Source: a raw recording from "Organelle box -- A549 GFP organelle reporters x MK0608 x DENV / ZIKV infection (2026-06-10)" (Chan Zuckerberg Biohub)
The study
Live A549 human lung adenocarcinoma cells, each well with one GFP organelle marker (SEC61B, TOMM20 or G3BP1) and one mCherry virus reporter, are filmed in 3D with or without dengue or Zika virus, in the antiviral MK-0608 (an inhibitor of viral genome replication) or its solvent DMSO.

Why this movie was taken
It is one of 16 fields of Zika virus plus 30 uM MK-0608 with this marker (well D4); the same marker was filmed in Zika plus DMSO and in uninfected cells with either treatment. Fields of a well may overlap and are not independent replicates. Top left: GFP-SEC61B (endoplasmic reticulum), a maximum projection that may not span the whole cell depth. Top right: label-free phase, one plane. Bottom left: mCherry pAL17, a ZIKV translocation sensor; from general knowledge, not the record, such sensors are ER-anchored and move to the nucleus once cut by viral protease. Bottom right: merge, GFP green, mCherry magenta. Four frames at 0, 6, 12 and 18 h after the first; filming began a few hours after virus addition, dose not given. 0.352 µm per pixel; spinning disk; fixed contrast, gamma 0.7, brightest parts can saturate; no bleaching, drift or focus correction. Cells can move, divide or detach between frames.

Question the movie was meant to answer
With Zika virus and MK-0608 present, do the sensor's location, the SEC61B pattern or the cells change over 18 h, and if so how?

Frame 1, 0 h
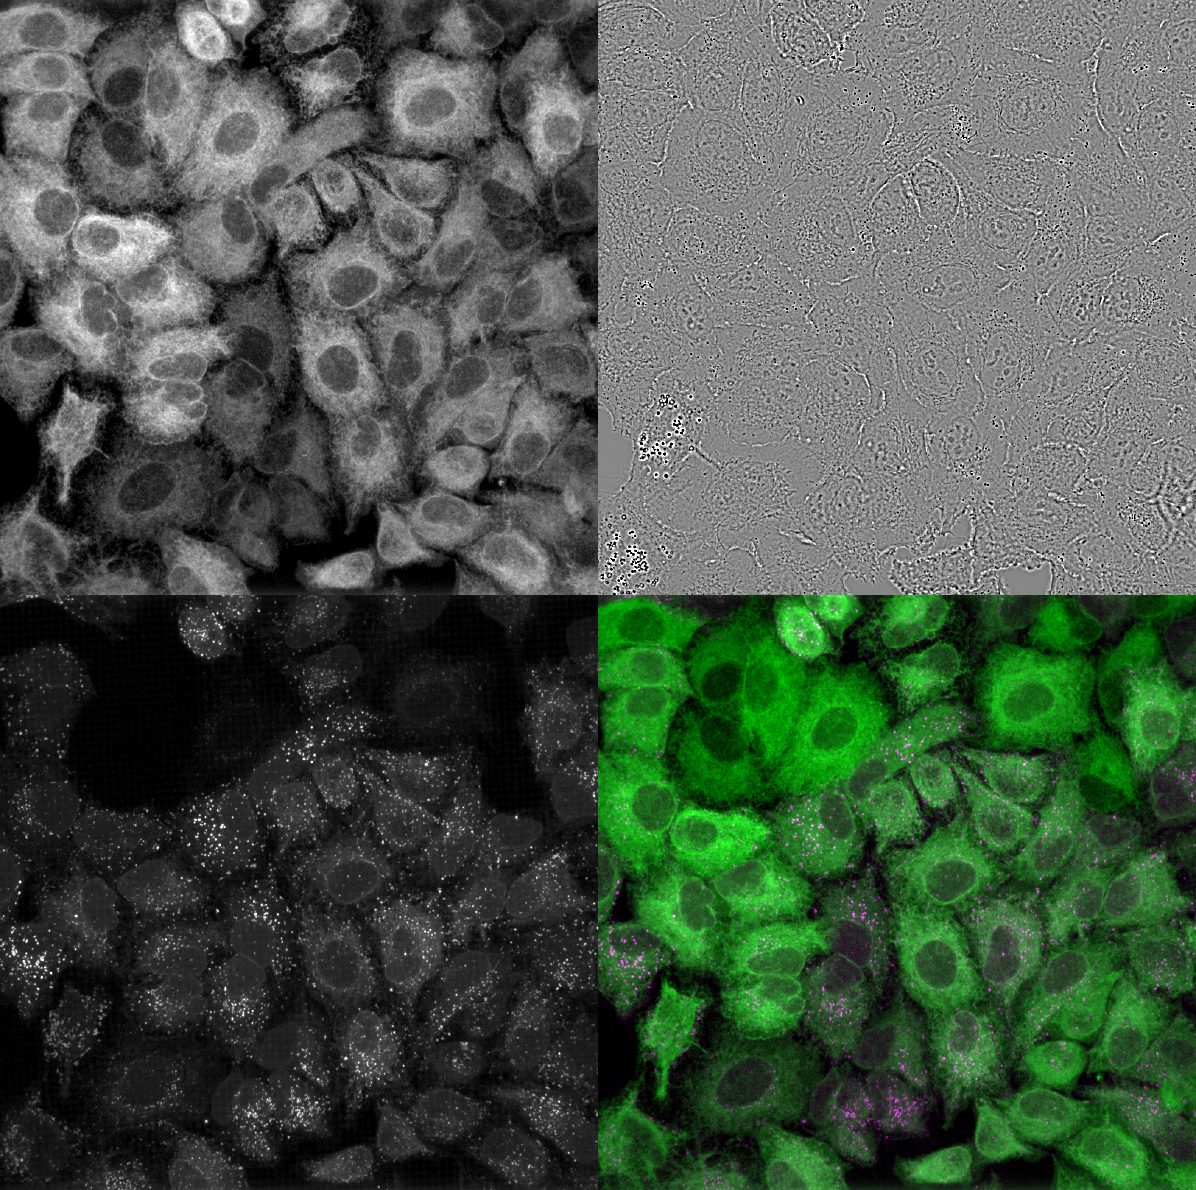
These A549 cells carry two reporters of the endoplasmic reticulum (ER), where Zika virus makes its proteins and copies its RNA. SEC61B belongs to the channel that threads new proteins into the ER. Viral RNA is translated there into a polyprotein, which the viral protease NS2B-NS3 helps cut; that protease should also free the sensor's mCherry to enter nuclei. MK-0608 blocks genome copying but not translation of incoming genomes, so a little protease could still form. The test is whether the sensor stays put and the ER keeps its shape.

A few hours after virus addition, most cells look intact and spread in a nearly confluent sheet. SEC61B outlines nuclei and fills the cytoplasm, thinning to a lacy network at cell edges, without an obvious compact mass beside the nucleus. Sensor levels vary widely, and two patches of SEC61B-positive cells, a larger one of about four cells and a smaller one further right, have almost none, so those cells cannot report protease. Elsewhere mCherry is faint and diffuse, rims some nuclei, and forms bright cytoplasmic puncta, possibly lysosomes, where mCherry resists degradation. Uninfected cells carry the same puncta, so they are not a sign of virus. Some nuclei carry weak signal, but none clearly outshines its cytoplasm, so widespread cleavage is not evident. One shrunken, spiky cell, granular in phase, is probably stressed or dying, from an unknown cause.

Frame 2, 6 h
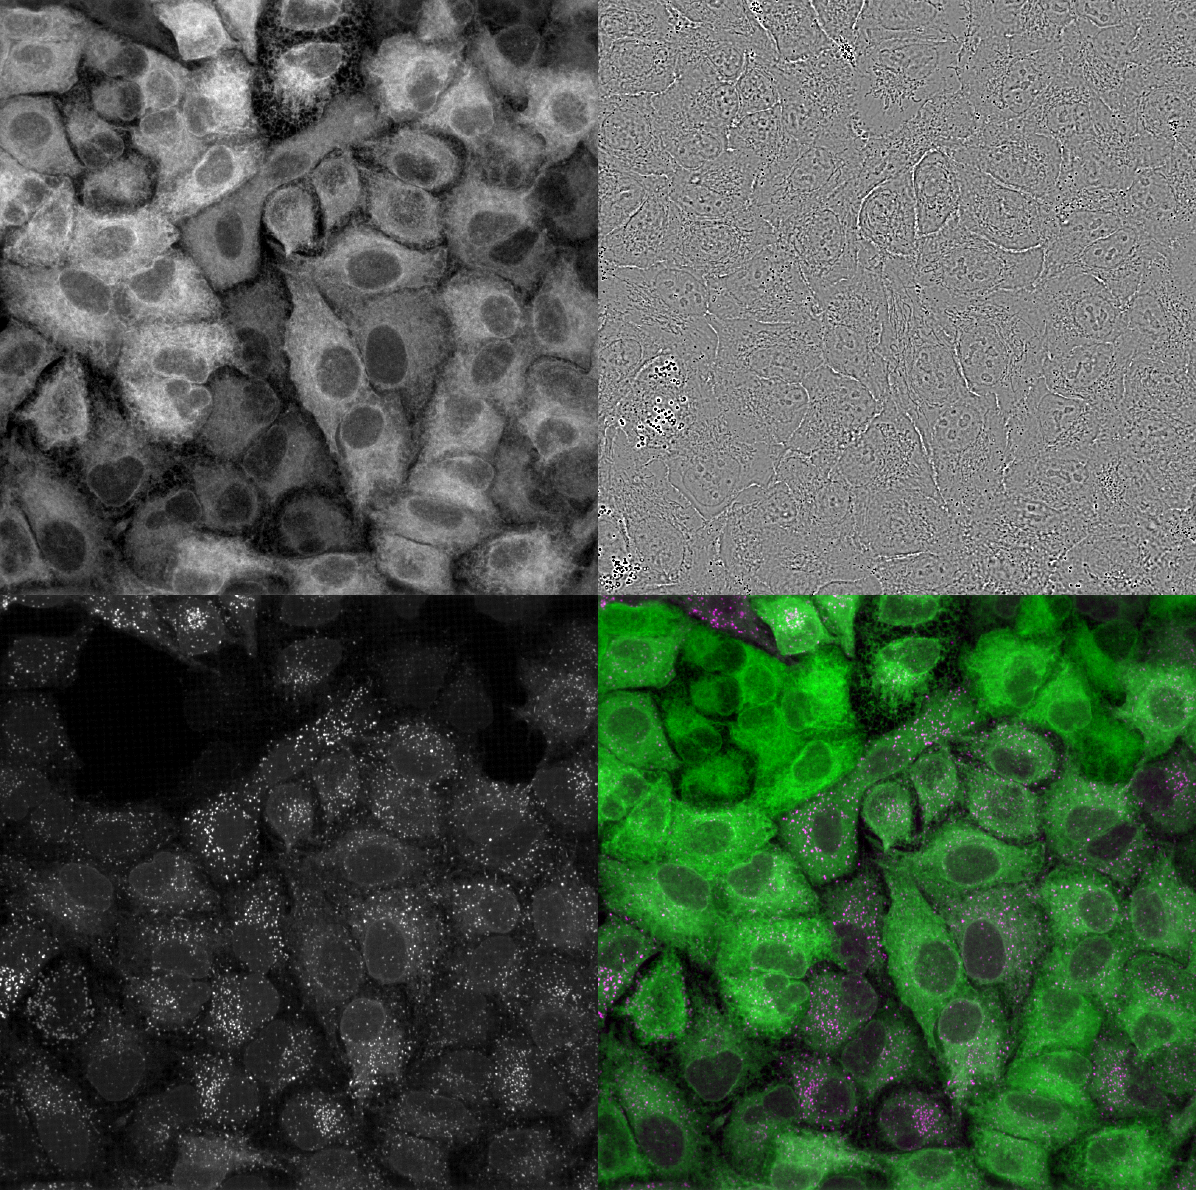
The cells are still growing, and nothing here shows active viral protease. The sensor-poor patch held about four large cells and now holds roughly seven or eight smaller ones. Most of these cells probably divided, passing the lack of sensor to their daughters, although no division was caught. A large cell near the upper right also appears to have become two. Neighbours have spread into the gaps along the lower and left edges, so the sheet is tighter.

Sensor-positive cells keep mCherry in puncta and faint cytoplasm; several nuclei are darker than their surroundings and none clearly outshines them. SEC61B still forms nuclear rims and a continuous network, without an obvious new mass beside the nucleus. This fits MK-0608 holding replication down, but also few infected cells or too little time.

The spiky cell I called probably dying has broadened and lost its long extensions, so dying now looks less likely, though it remains granular in phase.

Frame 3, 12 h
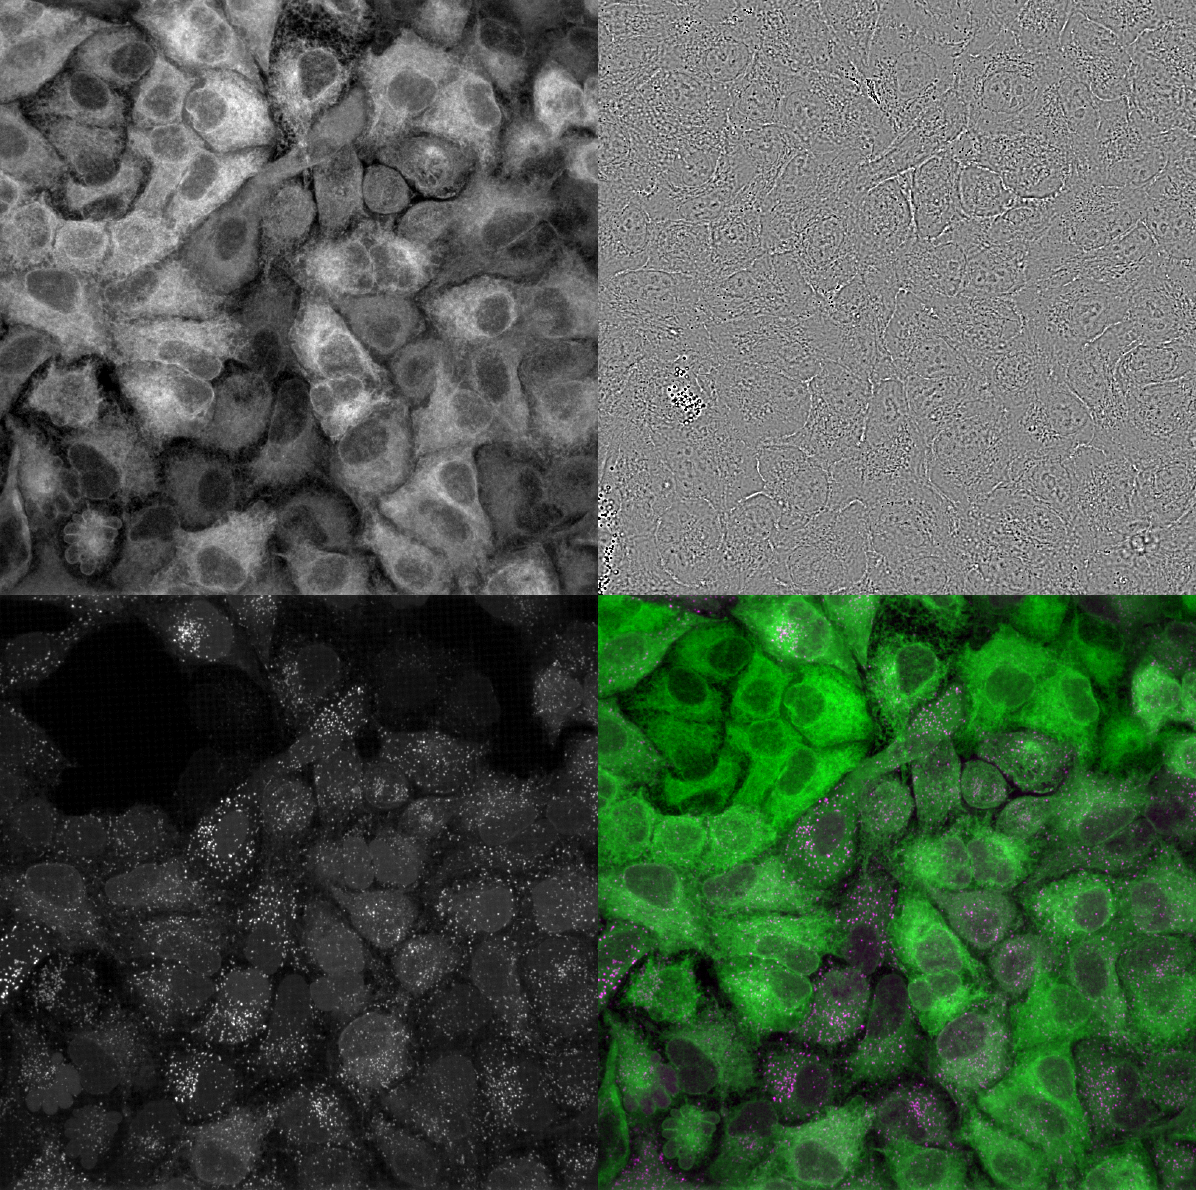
The first cells with probable viral protease activity now appear, while the sheet keeps proliferating. At the lower left, two nuclei have a petal-like outline traced by SEC61B, with the lobes set around a concentrated SEC61B mass. Both hold uniform mCherry: one is about three times as bright as its surrounding cytoplasm, the other more weakly filled. That combination fits sensor cleavage in cells whose ER is gathering beside the nucleus and pressing into it. In Zika plus DMSO such petal nuclei around ER masses are common; uninfected fields have lobed nuclei too, but without filling, so lobing alone is not proof of infection.

In the centre, three large cells have apparently been replaced by pairs of smaller neighbours. Each pair shares its predecessor's reporter levels, and one sits side by side in mirror image. Most likely all three divided, though mitosis itself fell between frames.

Elsewhere most sensor remains in puncta and diffuse cytoplasm, and a few nuclei in the centre and right are only modestly brighter than their cytoplasm. Zika plus DMSO fields already have 20 or more filled nuclei at this time, so the drug is probably holding most cells back. SEC61B still marks nuclear rims and a spread network in most cells, but it is denser beside the nuclei of two central pairs, and one sensor-positive cell right of the centre has gained a compact patch over its nuclear region. This could be early remodelling, or cell thickening or overlap. The granular cell persists, again arguing against rapid death.

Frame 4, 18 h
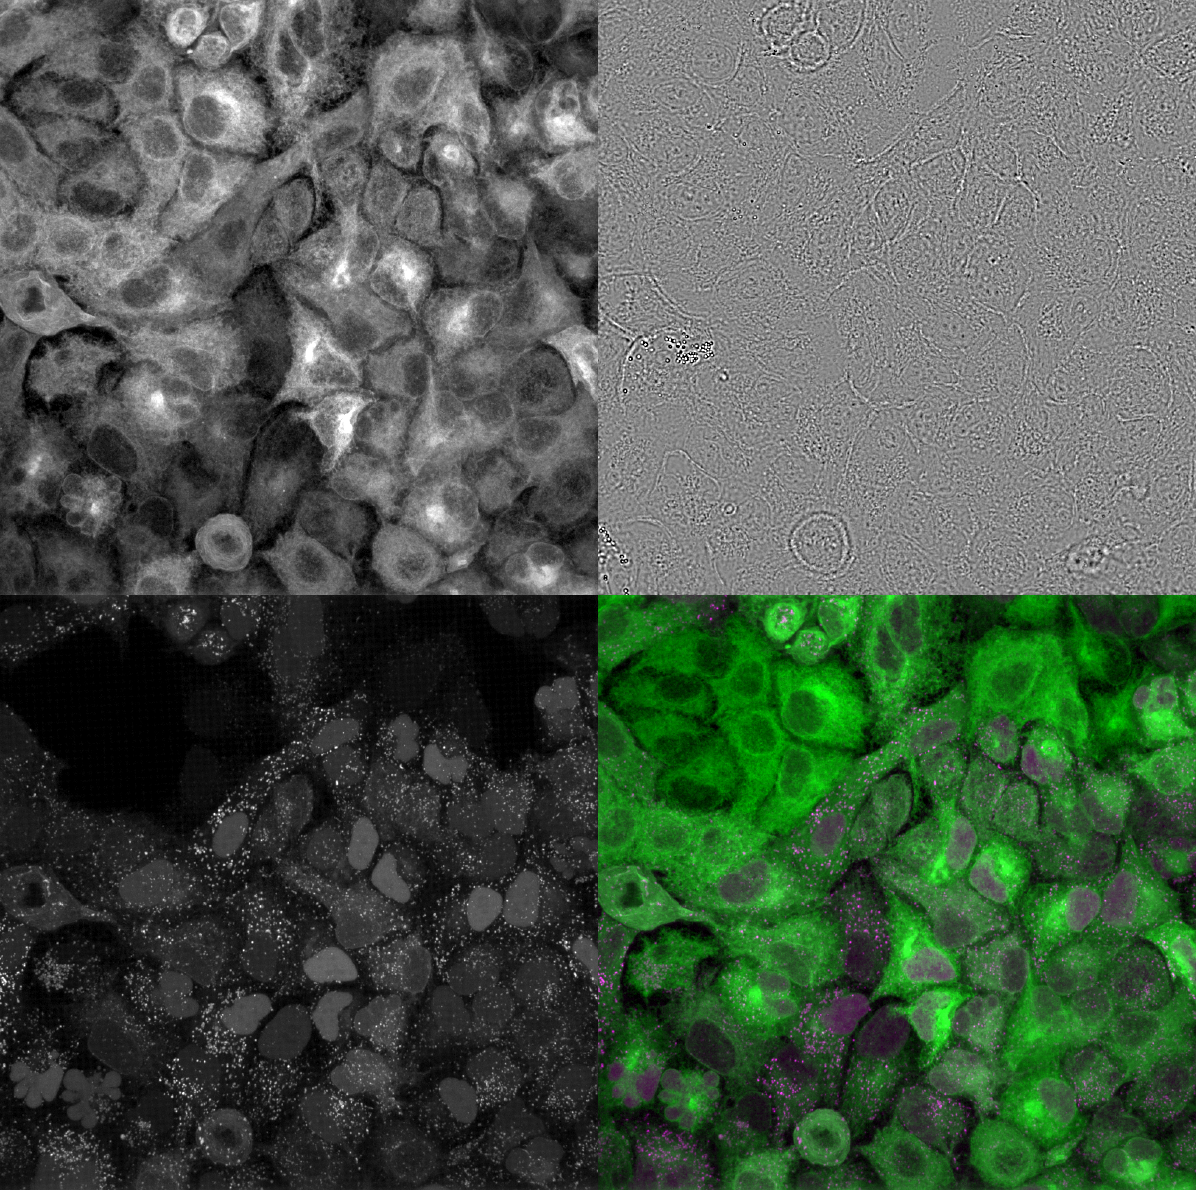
Viral protease now appears active in many cells despite MK-0608, but later than without it. About fifteen nuclei, mainly in the centre and right, are at least twice as bright in mCherry as their cytoplasm, as expected if NS2B-NS3 has cut the sensor. Total mCherry and SEC61B hardly change, so this is redistribution rather than more reporter. Several of these cells have gathered SEC61B into compact masses beside nuclei, some of them indented. Flaviviruses concentrate ER into perinuclear replication compartments [PMC10754076], and uninfected fields with drug or DMSO show no comparable wave of nuclear filling, so infection is the likeliest cause.

The cell with the SEC61B patch at 12 h now has a filled, indented nucleus, so that patch was probably early remodelling. Two of the three central pairs now have all four nuclei filled, while the third, richer in sensor, has not; most likely infection was shared by sisters. One filled pair has become narrow and angular, probably under stress.

Zika plus DMSO fields show about five filled nuclei at 6 h and more than 20 at 12 h, so this field runs roughly 6 h behind. That supports MK-0608 slowing replication without stopping it, though each treatment is a single well.

Other cells show little change, and sensor-poor cells cannot report protease. A cell at the left edge and a rounded one near the bottom exclude SEC61B and sensor from a dark central block without a nuclear rim, so both are probably in mitosis. A small cluster at the top has rounded, for an unknown reason.

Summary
The SEC61B-marked ER is where Zika virus translates its polyprotein. The viral protease NS2B-NS3 forms there and should release mCherry from the ER-anchored sensor into nuclei. MK-0608 blocks genome copying, so it should limit protease indirectly. At 0 h most sensor lay in puncta and faint cytoplasm, and SEC61B formed nuclear rims and a spread network. By 6 h the sheet had tightened and the larger sensor-poor patch held more, smaller cells, probably after division. By 12 h three central cells had apparently divided, and the first two mCherry-filled nuclei appeared, petal-shaped around SEC61B masses; another cell had a compact SEC61B patch over its nucleus. By 18 h about fifteen nuclei were at least twice as bright as their cytoplasm, and several of those cells had dense SEC61B masses against indented nuclei. The early-patch cell was among them. Protease had therefore probably accumulated enough to cut much of the sensor, as the ER was reorganised. Most cells stayed attached and two were probably in mitosis at 18 h, though a few became narrow, angular or rounded.

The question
Yes, all three change, mostly between 12 and 18 h. Sensor moves into about fifteen nuclei, SEC61B condenses beside some of them, and a few cells change shape after earlier growth. The 0 and 6 h frames provide the baseline, 12 h shows the first filled nuclei and early ER change, and 18 h shows the clear response. Many other cells keep a spread ER and unfilled nuclei, while sensor-poor cells cannot report. The comparison fields help with why. Uninfected cells with drug or DMSO show no such wave of filling, so it depends on virus. Zika plus DMSO shows about five filled nuclei at 6 h and more than 20 at 12 h in each of two fields, and a second field of this drug-treated well is also late. MK-0608 therefore most likely delays infection by roughly 6 h rather than blocking it, in line with the compound acting on viral RNA replication [PMC4862633]. Each treatment is a single well, so the size of the delay remains uncertain.

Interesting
1. Two of the three central pairs that appeared at 12 h have all four nuclei filled at 18 h, while the third pair, richer in sensor, has not. Sisters may inherit infection together, and abundant sensor does not by itself cause filling. I am fairly sure of the contrast, less of the parentage. Imaging every few minutes through division, followed by staining for NS3 or double-stranded RNA, would test this.

2. Two lower-left cells have petal-like nuclei around a SEC61B mass at 12 h, already carrying mCherry, and fill further by 18 h. Similar petals are common in Zika plus DMSO, which favours ER pressing into nuclei over faulty division. Lobed nuclei also occur in uninfected fields, so infection may exaggerate an existing tendency. Imaging DNA, lamin and SEC61B every few minutes, with and without virus, would test both.

3. Some filled nuclei lack an obvious ER mass, whereas the 12 h patch preceded clear nuclear filling. Remodelling and cleavage may follow different thresholds, although projection can hide masses. I am moderately sure of the mismatch. Frequent 3D tracking of single cells, followed by viral RNA staining, would establish the order.

